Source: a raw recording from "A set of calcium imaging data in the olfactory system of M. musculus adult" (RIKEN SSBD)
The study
In vivo two-photon GCaMP imaging of the adult mouse olfactory system (sensory neurons, their terminals in glomeruli, mitral/tufted cells), comparing activity during nasal airflow and during odors at several dilutions.

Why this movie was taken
It is one trial of a concentration series with guaiacol, acetophenone and blank trials; here guaiacol 1:8100, the weakest of the dilutions listed (odor and dilution inferred from the file label). The mouse is alive and tracheotomized, with artificial sniffing, one cycle per 0.6 s (inferred). GCaMP3 reports calcium in mitral/tufted cells, probably dendrites in glomeruli (inferred). Both panels show the same 453 x 24 µm strip. Top: gray fluorescence, fixed contrast, lightly smoothed. Bottom: dF/F against the 48-53 s mean, 4 µm blur: black no change, red +30%, yellow +80%, white +150% or more, blue -25%, cyan -50%. 214 frames, 0.103 s apart, each the mean of 3 scans, cover 48.0-69.9 s of a 73 s recording. Stimulus times are not recorded; odor onset near 55 s is inferred from sampled trials of the series. There is no breathing trace and no correction for motion or bleaching; detector offset is not subtracted. The recording was not chosen for its content and may be uneventful.

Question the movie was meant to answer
Does mitral/tufted calcium change during this odor trial, and if so where along the strip, when and in which direction?

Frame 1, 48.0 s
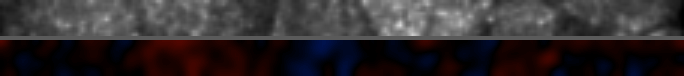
The strip probably crosses a row of glomeruli in the olfactory bulb, where the GCaMP3-bearing dendritic tufts of mitral and tufted cells meet sensory axons. About six mottled patches, roughly 40-80 µm wide and separated by darker gaps, fit glomerular neuropil. From other work, each glomerulus collects axons from sensory neurons that express one odorant receptor. Those axons release glutamate onto the tufts, while periglomerular and other local interneurons inhibit both sides of the synapse. An odor can therefore raise calcium in some glomeruli and lower it in others. Airflow alone can also drive mechanosensitive sensory neurons, so with artificial sniffing the tufts may never be truly silent. The trial asks whether very dilute guaiacol adds to, or suppresses, that ongoing activity.

The tufts are now in their pre-odor state, about 7 s before the inferred onset. Calcium is slightly above the baseline mean across one patch, and slightly below it in the dim patch between that one and the brightest patch; elsewhere deviations are small and mixed. Differences that fill whole patches hint at glomerulus-specific spontaneous or sniff-driven activity, but a single frame cannot exclude noise or slight movement. Resting brightness probably reflects sensor expression and focal depth as well as calcium, so the brightest patch need not be the most active.

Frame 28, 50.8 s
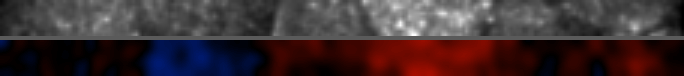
Before the inferred odor onset, the tufts already cycle through calcium rises and falls, with different timing in different glomeruli. The brightest patch peaks about every 0.6 s, at 48.4, 49.0, 49.6, 50.2 and 50.8 s, reaching 12-18% above its mean and falling 9-13% below it in between. The dim patch beside it beats almost in step, a few hundredths of a second earlier. The patch beyond the dim one swings by only about 6-8% and peaks roughly 0.18 s after the brightest, so it is low when the brightest peaks at 50.8 s.

These swings fill whole patches and repeat at the 0.6 s artificial sniff period, which favors airflow-driven glomerular activity over noise. In other work, airflow alone drives sensory axons in about half of all glomeruli, with strength differing between them (PMC13116878), and mitral and tufted cells prefer different sniff phases (PMC7378796). The lag here, about 30% of a cycle, probably reflects different sensory timing or local inhibition. Tissue texture holds still between high and low phases, which argues against movement as the source. Any guaiacol effect must exceed or retime this rhythm.

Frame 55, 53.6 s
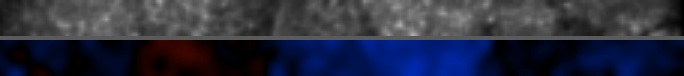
The mitral/tufted tufts still cycle before the inferred odor onset, with no lasting gain or loss of calcium. The brightest glomerulus keeps its 0.6 s beat, peaking at 51.4, 52.0, 52.6 and 53.2 s at about 9-14% above its mean and dipping to about -13% between, and it is in a trough at 53.6 s. The dim neighbour follows closely with smaller swings. The patch beyond that peaks near 51.6, 52.2, 52.8 and 53.4 s, again about 0.2 s behind the brightest.

The average over each sniff stays within about 2% of baseline in every patch, so the tissue is in a steady, airflow-paced state. A lag this constant from sniff to sniff suggests a fixed property of each glomerulus, probably when its sensory neurons respond to airflow and how quickly local inhibition cuts the response. Pump-linked focus changes would tend to move neighbouring patches together, so they explain the staggered timing poorly. The patch just beyond the brightest one is less regular, taking one larger rise of about 12% at 52.6 s, which shows how much activity can vary without odor.

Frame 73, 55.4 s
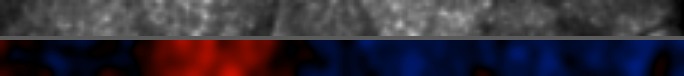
The patch that lags the brightest one now gains calcium beyond its usual rhythm, giving the first candidate guaiacol response. It stays near baseline through 55.0 s and rises on its normal beat at 55.2 s, but slightly higher than usual, to about 12%. By 55.4 s, when it should be falling back below its mean, it has instead reached about 13-18%. The excess is modest, but it spans the patch and its dimmer flank and fades at the dim neighbour's edge, so one glomerulus or two adjoining ones may be involved. Probably sensory neurons that bind guaiacol are adding glutamate to these tufts, close to the inferred onset. Excess over one part of a sniff does not yet establish a response.

The brightest glomerulus keeps its 0.6 s beat, with peaks of 13-15% at 53.9, 54.4 and 55.0 s. Its trough of about -7% at 55.3 s is shallower than the -14% at 54.8 s and shallower than any earlier trough, so it may be starting to receive extra drive too. A tissue-wide focus shift would not readily explain an excess confined mainly to one patch.

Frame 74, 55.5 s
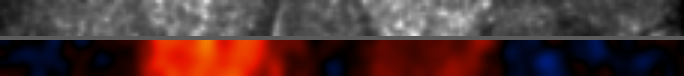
The mitral/tufted tufts of the candidate glomerulus keep gaining calcium, which strengthens the case for a guaiacol response. Within 0.1 s they climb from about 13-18% to roughly 35-40% above baseline, several times any earlier sniff-linked swing. The gain spans the whole patch and drops off at its outer edge, while the narrow bright rim just across the border, on the dim neighbour's side, begins to rise too, to about 15%. The tufts also brighten in the raw fluorescence while their texture stays in place, so sideways movement is an unlikely cause. Probably one inhalation carried enough odor to drive a burst of sensory glutamate release, with tuft spikes and dendritic amplification adding calcium. Which of these contributes most cannot be told from calcium alone.

The brightest glomerulus swings from about -5% to 12% above its mean, roughly as its own beat predicts, so this alone is not evidence of odor drive. The body of the dim neighbour stays near baseline and the far patches slightly below, so the strong gain remains local.

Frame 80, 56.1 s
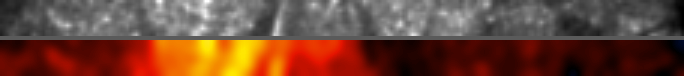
The candidate glomerulus takes a second calcium step, and its dim neighbour now joins, so the response is both building and spreading. The first glomerulus reaches about 46-50% above baseline at 55.6 s, sags by almost a third by 55.8 s, then climbs to roughly 50% in its core and 65-75% toward the dim neighbour by 56.1 s. Peaks about 0.5-0.6 s apart fit one burst of sensory glutamate release per sniff, each adding to calcium not yet cleared; slow GCaMP3 decay probably helps fill the gap.

Recruitment is staggered. The narrow bright rim beside the candidate is already at 25-28% at 55.6 s, when the body of the dim neighbour is near baseline; that body starts only at 56.0 s and reaches about 28% by 56.1 s. The rim may therefore belong to a separate unit. The patch beyond the candidate's outer edge also makes a first small rise, to about 10% at 55.7 s. Later starts could reflect lower guaiacol sensitivity or early inhibition.

The brightest glomerulus peaks at 21% at 55.6 s, its tallest beat so far, then dips only to -6%. In a blank trial of the same series this glomerulus rises to 40-50% at the same moment, so air switching or traces in the carrier can excite it without guaiacol.

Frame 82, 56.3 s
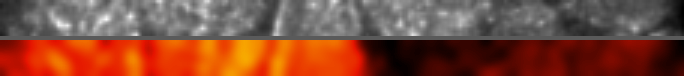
A third glomerulus now joins strongly, so mitral/tufted recruitment is staggered across three neighbours. The patch beyond the candidate's outer edge climbs from about 14% to 37% above baseline in 0.2 s, building on its small first rise one sniff earlier, and its streaks brighten in place. The dim neighbour also gains, to roughly 40%, and the rim beside it to 55%. Meanwhile the candidate falls from 50-65% to about 40-50%, as expected when calcium clears between sniff-locked bursts. Opposite changes in adjacent patches make a shared focus shift a poor explanation.

The candidate led by one sniff, and the two later glomeruli take their first large step on the next. This fits receptor populations that reach threshold at different times as guaiacol accumulates, with local inhibition perhaps delaying the later ones.

The brightest glomerulus peaks at about 11% at 56.2 s, on its usual beat and at its usual size, and is on its way down at 56.3 s. The active glomeruli next door are therefore not visibly suppressing it, nor is odor adding to it. Its calcium ends abruptly at the border with the dim neighbour, which shows how separate the two inputs are.

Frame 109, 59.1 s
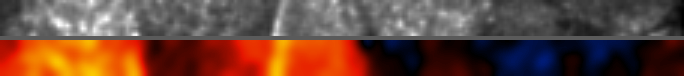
The mitral/tufted response is now being redistributed: the first glomerulus to respond lets go while the two later recruits hold or strengthen. Its core falls from about 41% above baseline at 56.7 s to 12-14% at the 57.8 s trough and about 10% by 59.1 s, too long for a sniff trough. The loss is graded in space. The outer part halves about 1.5 s after its peak, parts nearer the dim neighbour take longer, and the border strip is still at 35%. Meanwhile the third glomerulus builds sniff by sniff, with peaks near 58, 66, 59 and 79%, the last at 58.8 s. The dim neighbour swings between about 35 and 60%, and its rim stays highest, mostly at 55-75%. So late onset does not mean weak drive.

Fading odor would not readily spare only the neighbours. More probably the candidate's receptors adapt, or interneurons inhibit its sensory terminals and tufts. In other work, glutamate input to single glomeruli adapts or builds over repeated inhalations of the same odor (PMC8059884), so the divergence may begin in the sensory input. The graded decay could mean two overlapping units, or signal from the rim reaching the strip.

The brightest glomerulus still cycles every 0.6 s, between about -10 and +10-15%, much as before odor. That gives little sign of lateral inhibition.

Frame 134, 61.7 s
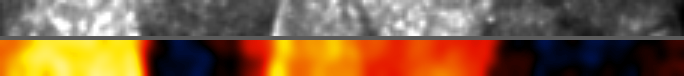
The mitral/tufted response surges again after a lull, and the brightest glomerulus now joins. The third glomerulus peaks near 80% at 59.4 s, eases through smaller sniff peaks to a trough of 35% at 60.9 s, then climbs to about 90% by 61.7 s. The dim neighbour eases to peaks of about 40% and then regains 60%. The brightest glomerulus keeps its ordinary beat, with peaks of 9-13% and troughs of -8 to -10% up to 61.4 s, then jumps across its full width to about 38%.

That jump falls near its expected peak but is two to three times the usual height. Its timing suggests a stimulus switch: the other trials of this series, including the blank, also show calcium shifting within about half a second of 61.5 s. Probably the odor or air stream changes then, giving one stronger or altered airflow pulse and more synchronous glutamate release. A rebound from inhibition is less supported, because the brightest glomerulus was not visibly suppressed beforehand.

The core of the first responder is back at baseline or slightly below and does not share the surge, so a shared focus shift is unlikely, and adaptation or inhibition still outlasts its drive. Its strip beside the dim neighbour stays near 30%.

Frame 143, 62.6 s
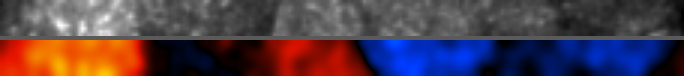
The mitral/tufted surge collapses, and the brightest glomerulus goes from activation into its deepest calcium loss so far. Its tufts drop from about 38% to 8% by 62.0 s, hover near baseline to 62.3 s with only a 5% bump where a sniff peak is due, then reach about -19% overall and -25% locally at 62.6 s, below earlier troughs of about -13%. Inhibition recruited by the surge could contribute. However, a blank trial from this series shows the same glomerulus falling to about -22% at 62.5 s, so guaiacol is not required. A change in air stream that removes tonic sensory drive, or after-depression of the sensory terminals, is at least as likely. One far patch also sinks to about -14% and the nearer one to -6%, so reduced drive may be widespread.

The third glomerulus peaks at 96% at 61.8 s and declines gradually to about 50%, and the dim neighbour falls from 60% to 20%, so residual calcium or lingering odor input keeps both raised. The first responder stays near baseline. Its border strip falls from about 30% to 9% together with the dim neighbour and its rim, which makes signal spilling across the border plausible. Stable texture and sharp borders argue against movement.

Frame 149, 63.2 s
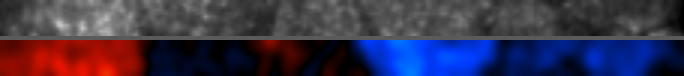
The sniff rhythm persists in the mitral/tufted tufts, but now rides on a lowered calcium level in the brightest glomerulus, while odor-evoked excitation elsewhere drains away. The brightest glomerulus recovers from about -19% to only -10% at 62.8 s, then sinks to about -24% by 63.2 s, with parts near -30%. That bump is on its expected beat, and its troughs 0.6 s apart show that rhythmic drive continues. A skipped inhalation therefore does not explain the lasting deficit; weakened sensory input or sustained local inhibition is more likely, and the blank trial's similar deficit means neither need depend on guaiacol. The far patches stay about 5-14% below baseline.

The first responder again cycles out of step with the brightest, slightly low at 62.8 s, slightly raised at 63.0 s and low again, much as before odor. Its return near baseline also argues against uniform bleaching.

The third glomerulus decays to about 22%, pausing near 39% at 62.7-62.9 s, probably as one sniff slows calcium clearance. The dim neighbour falls to baseline. Guaiacol drive is probably waning, though the odor's end is unrecorded.

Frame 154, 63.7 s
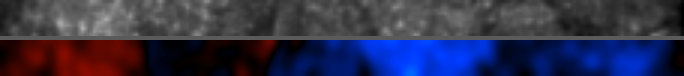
The mitral/tufted tufts complete another sniff cycle while the odor response keeps draining, so rhythmic drive continues without restoring pre-odor calcium. The brightest glomerulus climbs from about -24% at 63.2 s to -7% at 63.4 s, then sinks to about -22% by 63.7 s. This peak comes about 0.6 s after the last and is slightly higher, but still falls short of baseline, consistent with weakened sensory input or sustained inhibition lowering the level on which each sniff acts. A slow focus change could add to the deficit.

The first responder keeps its separate timing, lowest at 63.3-63.4 s and slightly raised at 63.6 s, as expected once odor drive has faded there. The dim neighbour now passes through baseline to about -8%, so it too is sinking below its pre-odor level after its excitation.

The third glomerulus pauses near 20% at 63.4-63.5 s, then falls to about 11%. Probably a sniff-timed input briefly offsets calcium clearance, though weak residual guaiacol drive remains possible.

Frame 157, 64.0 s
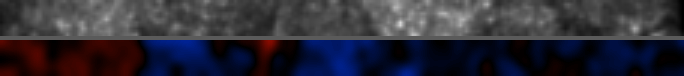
The brightest glomerulus takes its next sniff-linked rise almost back to pre-odor calcium, so its deficit may be starting to lift. Its tufts are near -23% at 63.8 s, reach about -10% at 63.9 s and about -3% at 64.0 s, as the same bright puncta intensify in place. The rise is on beat, 0.6 s after the -7% peak, and continues a climb in successive peaks from -10%; probably sensory glutamate release is recovering or local inhibition is relaxing. Far patches also return toward baseline, so a shared change in airflow drive or focus may contribute.

The first responder again runs out of step, sinking from near baseline to about -9%. The dim neighbour remains about 8-11% low instead of following the brightest one, so their coupling is now looser than before odor.

The third glomerulus eases from about 11% to 5%, consistent with calcium clearance. The border strip stays slightly raised, by roughly 5-10%, although both neighbours are below baseline. Spillover alone would not do that, so part of it may be a separate unit, unless a slight edge shift creates it.

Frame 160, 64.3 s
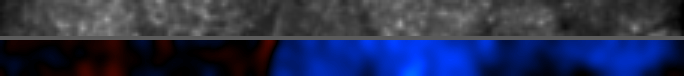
The brightest glomerulus swings down again, because its sniff peaks are recovering while its low phase stays depressed. Its tufts decline steadily from just below baseline to about -21% by 64.3 s, with puncta dimming in place, close to the trough expected 0.6 s after the last. That trough is marginally shallower than the -23% before it. The dim neighbour falls with it to about -14%, and one far patch to -15% while the nearer one reaches only -7%. The deficit thus spans several glomeruli unequally, probably through loss of sensory drive or widespread local inhibition, although a tilted focus shift could add to it.

The first responder keeps its own timing, rising from about -7% to +6% at 64.2 s, on its 0.6 s beat, then returning to baseline. The border strip stays slightly raised against the sinking dim neighbour, further weakening spillover from there.

The third glomerulus drops close to baseline, so little odor-evoked calcium remains.

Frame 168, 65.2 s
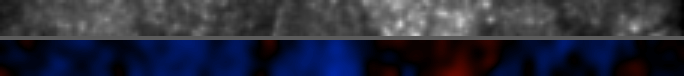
The brightest glomerulus is climbing out of its deficit sniff by sniff. Its tufts are at -21% at 64.5 s, jump to about -2% by 64.7 s, sag to -19% at 65.0 s, then rise just above baseline at 65.2 s, highest in their outer half. Each rise takes about 0.2 s and each decline 0.3-0.4 s, as expected if a sniff-timed glutamate burst is followed by slower calcium clearance and GCaMP3 decay. Peaks have risen step by step from -10% at 62.8 s, and troughs have eased from -24% to -19%, so sensory input is probably recovering or inhibition relaxing.

The dim neighbour stays 10-14% low, so recovery is glomerulus-specific and not a shared return of focus or drive. The first responder still cycles out of step with the brightest one, reaching about 6% at 64.9 s and -8% by 65.2 s. The third glomerulus lies a few percent below baseline, so its odor-evoked excitation has probably ended. The border strip returns to baseline.

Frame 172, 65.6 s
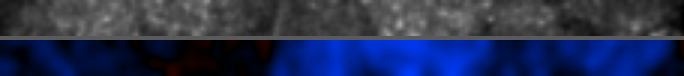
The brightest glomerulus passes its peak and falls into another low phase, so recovery is slow and carried mainly by the sniff peaks. Its tufts are about 3% above baseline at 65.3 s, -4% at 65.4 s, -12% and then -18% by 65.6 s, with puncta dimming in place. Successive peaks have risen from well below baseline to just above it, while the low phase, at -18%, is only slightly shallower than the -21% at 64.3 s. Its average over the sniff is therefore rising, but inhibition, or loss of tonic sensory input, still holds the tufts down between bursts.

The first responder follows its own timing, rising from -8% to about 5% by 65.5 s, 0.6 s after its last peak, then nearing baseline. Its gain stops sharply at the dim neighbour, which stays about 11-16% low. The far patches fall with the brightest glomerulus, so shared drive or a tilted focus shift may contribute. The third glomerulus remains slightly low, with no renewed odor response.

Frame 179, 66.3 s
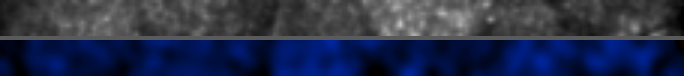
The mitral/tufted tufts complete another sniff cycle, repeating the last one closely, with odor-evoked excitation gone. The brightest glomerulus climbs from about -18% to 3% in 0.2 s at 65.8 s, sinks to -18% by 66.2 s and starts up again. Peak and trough match the previous cycle in timing and size, so its recovery pauses here at an average still 5-8% low.

The first responder keeps its own timing, about 7% low at 65.8 s and near baseline at its 66.1 s peak, lagging the brightest as it did before odor. The dim neighbour stays 10-16% low, and its sniff rhythm is about half its pre-odor size. Both were excited by the odor, yet only the dim neighbour stays depressed, so prior excitation alone does not predict the deficit. Presynaptic inhibition or weaker sensory input could underlie it. Ordinary bleaching is a poor explanation, because the dim neighbour loses at most about 3% over the same period of a blank trial. The third glomerulus stays about 5% low, as it does in the blank without any odor, so this need not be an after-effect.

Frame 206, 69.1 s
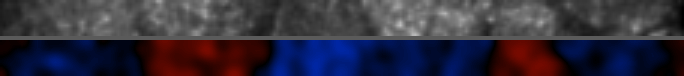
The brightest glomerulus regains almost its pre-odor state, so its deficit was temporary. Its sniff peaks rise from 3% to 8% at 66.4 s and 10-11% at 67.0-68.3 s, and its troughs ease from -18% to about -13 to -15%, close to the +9-18% and -9 to -14% seen before odor. Sensory drive has probably returned or inhibition relaxed. This takes about four seconds from the 63.2 s low and resembles recovery in the blank trial, where peaks also return but troughs stay somewhat deeper.

The first responder cycles between about -7% and +10% throughout, peaking at 66.6, 67.2, 67.8, 68.5 and 69.1 s, which is its ordinary pre-odor rhythm. The patch just beyond the brightest glomerulus does change: it climbs from about -10% at 66.3 s to peaks of 11-13% at 68.4 and 69.0 s, its speckled neuropil brightening in place. It fluctuates in this way before odor and in the blank as well, so this is more likely spontaneous than a late guaiacol response.

The dim neighbour stays 7-15% low with a weak rhythm, probably from sustained inhibition or weak input. The third glomerulus remains about 5% low.

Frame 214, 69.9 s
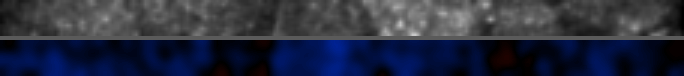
The mitral/tufted tufts end the recording in rhythmic sniff-linked cycling, with no sustained odor response. The brightest glomerulus goes from about -14% at 69.2 s to +8% by 69.5 s, then back to -15% at 69.8 s. Its troughs 0.6 s apart and quick rise fit a sniff-timed glutamate burst followed by calcium clearance, at nearly the size seen before odor.

The first responder returns to about 10% at 69.6 s after dipping to -7% at 69.4 s, and the patch just beyond the brightest glomerulus peaks again at about 7%, lower than its 69.0 s high. The first responder still peaks about 0.17 s after the brightest glomerulus, the same lag as before odor, so the odor did not lastingly retime these two. The lag is perhaps set by sensory timing or local inhibition. Staggered peaks also argue against one shared focus shift.

The dim neighbour stays 8-14% low and barely joins the rhythm. Lasting inhibition or weak input could explain this better than bleaching, since other patches have returned near baseline. The third glomerulus remains about 6% low, with no odor-evoked excitation left.

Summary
Sensory axons release glutamate onto mitral/tufted dendrites in glomeruli, while local interneurons restrain both; artificial airflow probably paces this input. From 48 to 55 s, glomeruli cycled on a 0.6 s beat, one of them lagging the brightest by 0.18 s. From 55.2-55.5 s that glomerulus gained calcium in sniff-locked steps, reaching about 50-65% above baseline at 56.1 s. A narrow rim beside it followed from 55.5-55.6 s, the dim neighbour from 56.0 s, and the glomerulus on its other side weakly at 55.6 s and strongly by 56.3 s. The core of the first responder fell to about 12-14% by 57.8 s, fastest at its outer side, but the later recruits persisted. The third glomerulus peaked near 80% at 58.8-59.4 s and 96% at 61.8 s, when the brightest briefly reached 38%. The brightest then dropped to troughs of -19 to -24% at 62.6-63.2 s and recovered to nearly its pre-odor swing by about 67 s. Odor-evoked calcium drained away by about 64.5 s, leaving only the dim neighbour clearly low. Adaptation and local inhibition could have shaped these differences, but neither was measured.

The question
Yes, calcium changes, mainly in three adjoining glomeruli at one end of the strip. It rises from 55.2-55.5 s in the first responder, from 56.0 s in the dim neighbour and from 55.6-56.3 s in the third. A blank trial of the same series shows no such rise in these three, so guaiacol is their likely cause, although stimulus times are unrecorded and only one trial per condition was compared. The brightest glomerulus is different. In the blank it rises to nearly 50% at 55.5-56.1 s and falls to -22% at 62.5 s, so its late decrease here need not be due to guaiacol. The 61.7 s surge coincides with calcium shifts in the other trials examined and probably marks a stimulus or airflow switch. The dim neighbour's lasting loss of about 11% is absent from the blank, which argues against bleaching.

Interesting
1. The earliest glomerulus lets go first, in a graded way from its outer side inward, while later ones persist and surge again. Receptor adaptation, inhibition between glomeruli or overlapping units could explain this. In other work, glutamate input itself adapts or builds across inhalations, and calcium suppression in mitral/tufted cells usually accompanies reduced glutamate (PMC8059884), so the input deserves testing first. Imaging glutamate and tuft calcium together, with GABA receptors blocked, could separate these causes.

2. Excitation and later depression do not match: the dim neighbour was excited and ends 8-14% low with a weakened rhythm, whereas the first responder regains its rhythm around baseline. Lasting presynaptic inhibition or reduced sensory input is possible. Repeated trials, a calcium-insensitive reference and GABA-B blockade would help.

3. The blank excites the brightest glomerulus strongly near 55.5 s, but in this trial it gains only one 21% beat. Perhaps activity in its guaiacol-driven neighbours, or guaiacol at its own receptors, cancels a response to air switching or carrier traces; trial-to-trial variation is equally open. Interleaved blanks with a recorded flow signal would test this.

4. The 0.18 s lag between the first responder and the brightest glomerulus is the same before and after odor and in the blank, so it looks like a stable property, probably set by airflow sensitivity or inhibition. Varied airflow and naris occlusion could test this.

